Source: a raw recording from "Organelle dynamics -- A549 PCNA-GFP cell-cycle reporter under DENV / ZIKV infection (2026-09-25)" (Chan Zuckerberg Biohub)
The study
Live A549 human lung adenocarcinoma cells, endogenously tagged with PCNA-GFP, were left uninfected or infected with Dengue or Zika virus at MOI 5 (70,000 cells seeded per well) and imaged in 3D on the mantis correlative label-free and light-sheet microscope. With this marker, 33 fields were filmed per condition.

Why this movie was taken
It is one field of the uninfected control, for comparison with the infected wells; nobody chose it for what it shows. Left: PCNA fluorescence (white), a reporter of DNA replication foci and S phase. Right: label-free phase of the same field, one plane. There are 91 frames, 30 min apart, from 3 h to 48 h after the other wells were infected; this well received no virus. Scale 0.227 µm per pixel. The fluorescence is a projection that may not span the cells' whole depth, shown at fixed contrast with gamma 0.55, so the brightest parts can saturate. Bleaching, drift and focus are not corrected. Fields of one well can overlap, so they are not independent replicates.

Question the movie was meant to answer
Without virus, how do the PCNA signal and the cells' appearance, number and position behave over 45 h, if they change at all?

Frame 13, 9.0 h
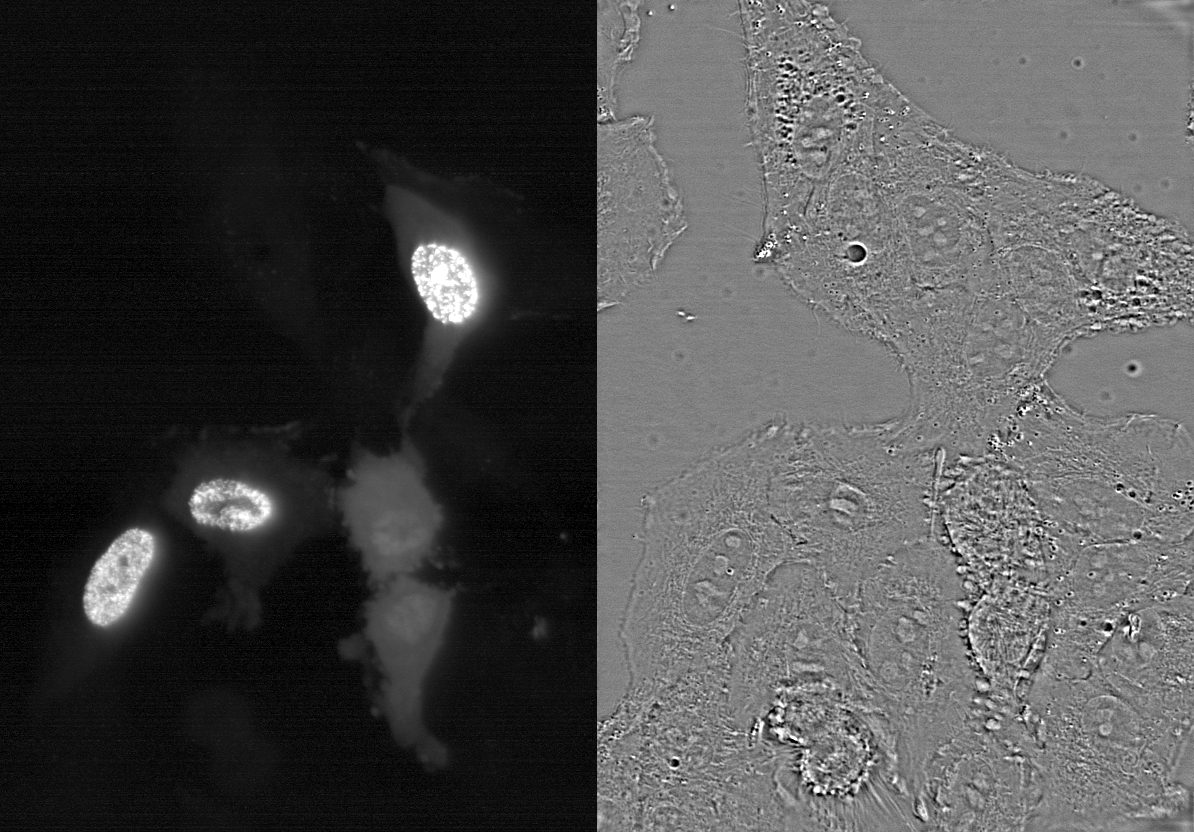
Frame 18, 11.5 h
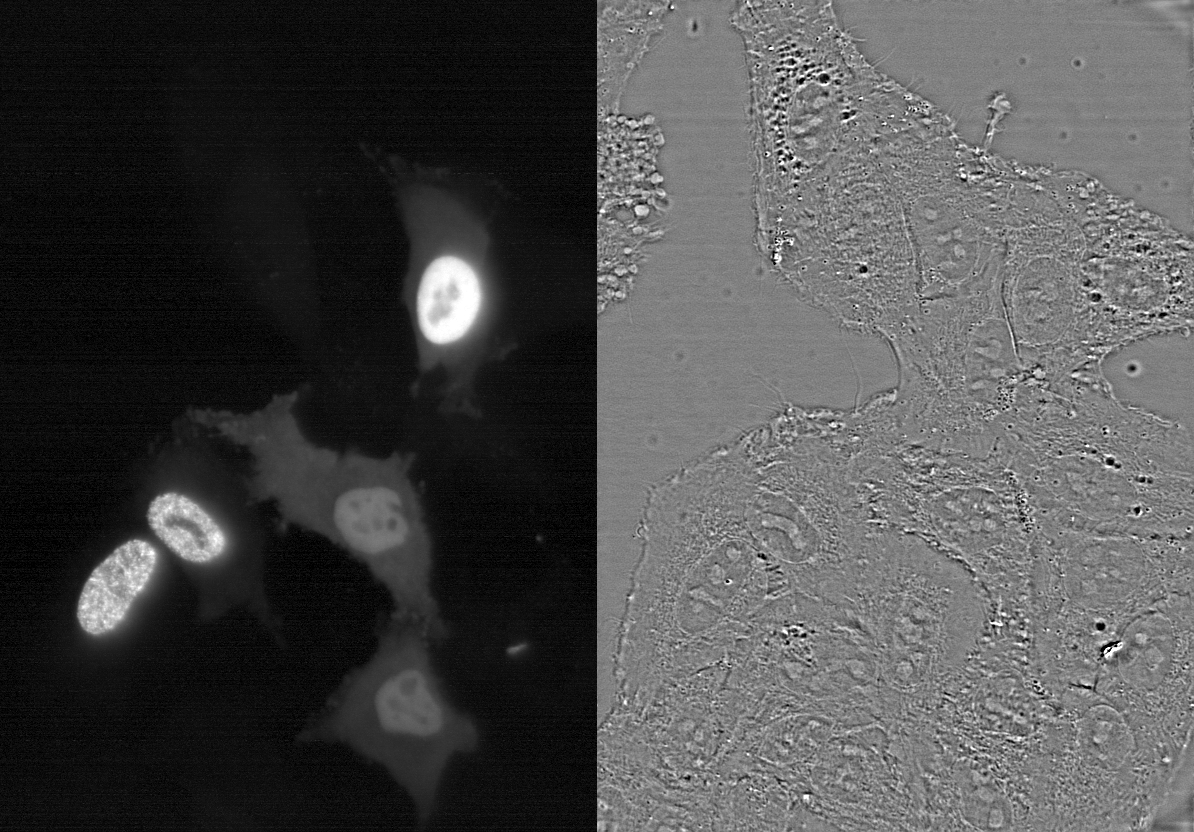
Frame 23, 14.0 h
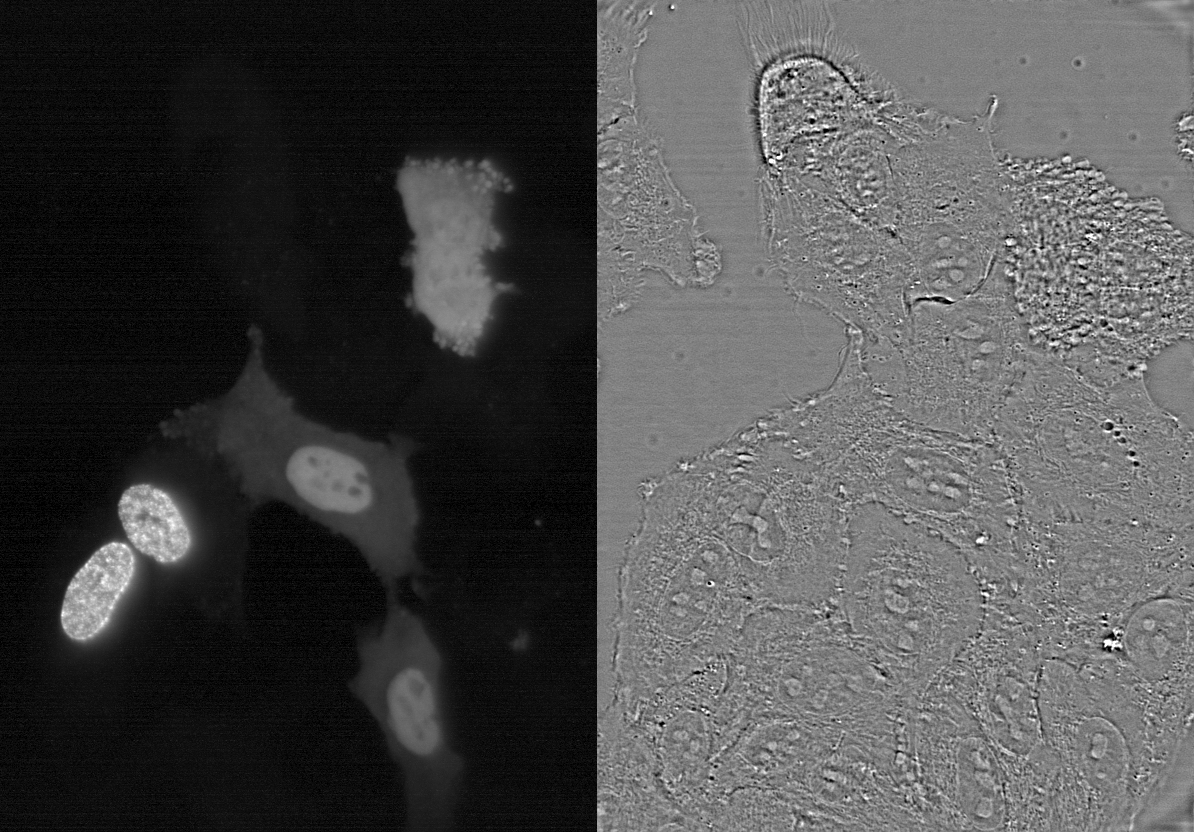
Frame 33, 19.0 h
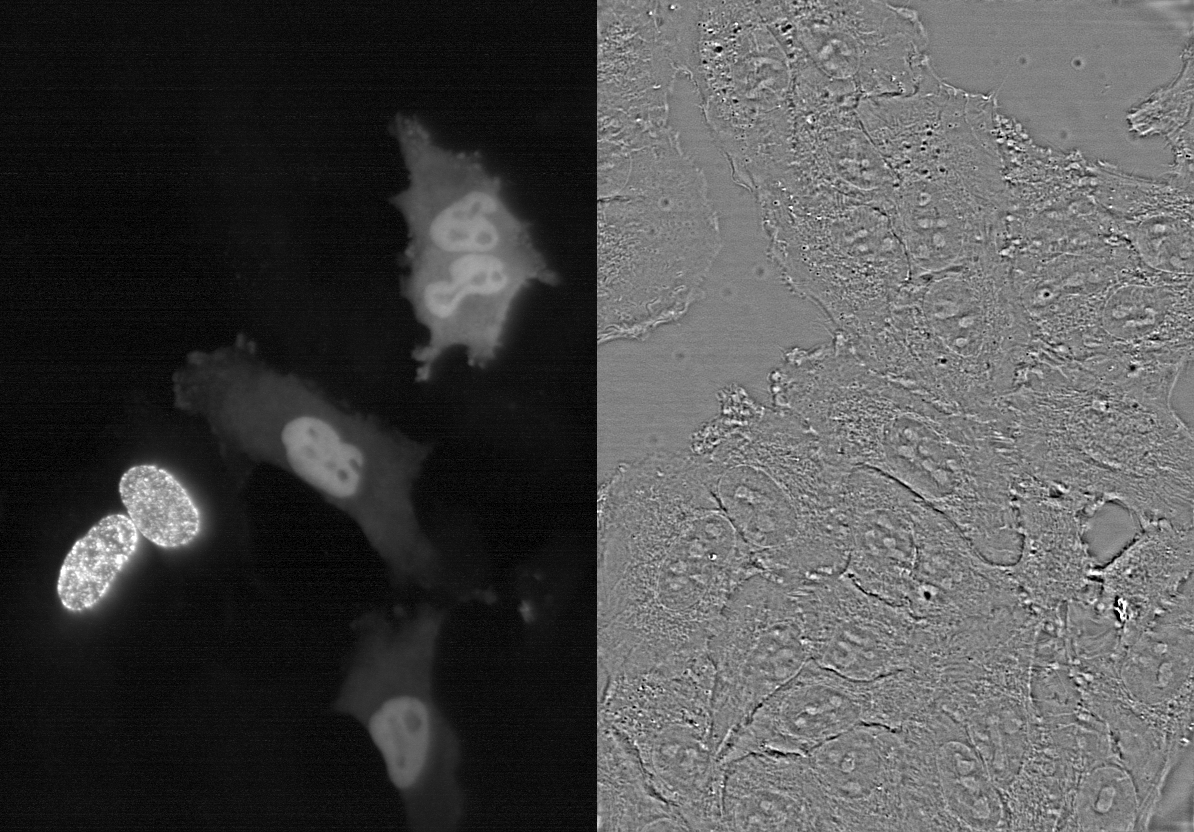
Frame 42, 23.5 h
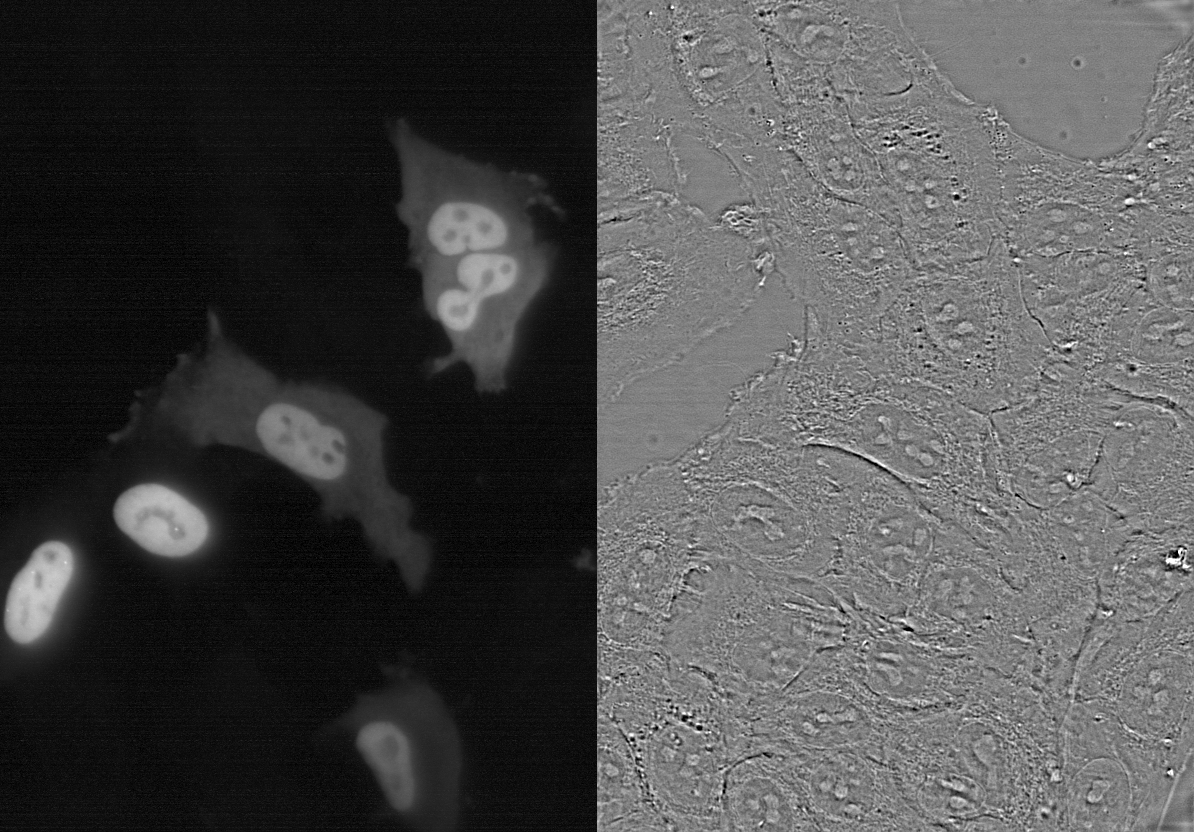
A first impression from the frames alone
The cell that enters S later catches up, so pairs converge by S exit and mitosis. The neighbouring pair enters S about 4 h apart (3.5 and 7.5 h), finishes about 1 h apart (22 and 23 h), and both cells are mitotic at 25.5 h. The bright cell's daughters enter 1.5 h apart (24.5 and 26 h), finish about 0.5 h apart and divide 0.5 h apart. In both pairs the later entrant has the shorter S. This could mean that S length compensates for G1 length, that origin firing tracks cell size, or that adjoining cells share a cue. Detection of weak first foci and 30 min sampling could account for part of the smaller lag, but hardly for 4 h shrinking to 1 h.

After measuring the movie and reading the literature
Late replicators catching up: not a general rule
In two pairs of neighbouring cells the one that began copying its DNA later finished almost together with the first, but across ten such pairs in the same well only four closed the gap and six widened it, about what chance variation in copying time would give.

First, what counts against my own reading: the sample is small, pairs share cells, everything comes from one well, and the tests that would decide mechanism (many lineages, cell mass, gap-junction block) cannot be run here.

The two convergences are real. In the main field, cell A forms replication foci at 3.5 h and neighbour B at 7.5 h; they lose them at 22.0 and 23.0 h and are both mitotic at 25.5 h. The bright cell's daughters start 1.5 h apart, finish 0.5 h apart and divide 0.5 h or less apart. Jittering events by a frame never removes the first convergence and removes the second in 19% of draws.

The inference that late entrants catch up does not hold as a rule. I timed 19 cells with a complete S phase in five uninfected fields: 14.0 ± 1.95 h. Of ten neighbour or sister pairs entering at least 1 h apart, four converge and six diverge by S exit; shuffled S lengths give 4.4 of ten. By mitosis the split is five and five. Since pairs share cells, the fairer count is seven clusters: four converge (two of them the reported pairs), three diverge. Mean lag change over these is zero at S exit. The net widening outside the main movie depends on field 0001, and disappears without it.

The plainest counterexample is a pair of adjoining sisters in field 0027, born at frame 17: entry 3.5 h apart, S exit 5 h, mitosis 4.5 h. In field 0001 a cell touching two sisters entered 3 h after them, left S 6-7.5 h after, and divided 11-12.5 h after. Of the four sister pairs seen being born and timed, two lags shrink and two grow. G1 and S lengths are not negatively related in nine cells (rho 0.34, p 0.37).

Seen: the timings, and that convergence is not the rule in these pairs. Inferred: that S length is essentially independent of entry order, and that the two pairs were selected from ordinary variation. Neighbours may have slightly similar S lengths (p 0.06), which shared lineage or field would explain. Size and contact signalling remain untested.

This agrees with Chao et al. (PMC6423720), who used PCNA foci in three human lines and found phases uncoupled within cells and sister differences uncoupled between phases. Only a small A549 example is added. The archive's lineage labels for 33 uninfected fields could settle it, plotting entry lag against signed lag change with regression to the mean modelled.

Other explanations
1. S length compensates for a long G1 (about 8%). For: main pairs, and 3→2 h (field_0027) and 4→2.5 h (field_0138). Against: 6 of 10 pairs diverge; G1-S not negative. Untested in large samples.
2. Adjoining cells share a cue (about 6%). For: main nuclei abut late in S; neighbour S lengths slightly alike (p 0.06). Against: adjoining sisters in field_0027 go 3.5→5→4.5 h; touching cells in field_0001 go 3→6-7.5→11-12.5 h. Gap-junction block cannot be done here.
3. Origin firing tracks cell size (about 4%). Untested: only projected nuclear area is available (A 3126, B 3604 px at entry).
4. Detection or sampling error alone (about 4%). Cannot explain 4→1 h; could remove the smaller convergence in 19% of jitter draws.
5. S shortens through the movie with culture or light: rho -0.34, p 0.16, n=19; not established, but would also favour apparent catching up. The movie's end also censors late finishers, which again favours apparent convergence.

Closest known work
PMC6423720 (Chao 2019; opened): PCNA foci in live RPE, U2OS and H9 cells. Phase durations are uncoupled within a cell under basal conditions, correlated between sisters, and sisters' differences in one phase do not correlate with their differences in another (text; Appendix Fig S11A cited, not seen). Same marker and question, larger sample; different cell lines, 10 min sampling. It predicts no systematic catching up. Stressed U2OS cells showed positive G1-S coupling, not compensation. Left as new here: only a small A549 example consistent with it.
PMC10769027 (opened, passages only): cell-mass variation keeps falling through S; mass, not S-entry lag.
PMC6095894 (abstract only): size control through G1 or S-G2 duration, depending on cell type.
PMC5464964 (abstract only): endogenous PCNA as cell-cycle reporter.

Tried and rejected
Detection error as the whole cause. Negative G1-S correlation (not found). Contact as a sufficient cue. My first count of 2 converging to 6 diverging outside the main movie overstated the case because pairs share cells; by cluster it is 2 to 3.
Projection: overlapping or out-of-plane nuclei could hide foci, but index steps are abrupt and whole-nucleus; the gamma was inverted before measuring.
The tracker failed for two crowded nuclei in field_0027; their times come from the first tracker (on 37, off 63; on 61, off 86) checked by eye. Scoring was not blinded.
Excluded: S exit not reached or ambiguous (some daughters in fields 0355 and 0138); cells already in S at frame 1; a field_0027 sister that shows no foci in the frames viewed up to frame 91 while its sister entered at 29; and nuclei from an abnormal division in field_0355 that entered S within about 0.5 h, where one small nucleus lost foci by about frame 66 while a larger one was still in late S at 91. The last two are divergences, so leaving them out favours the finding.

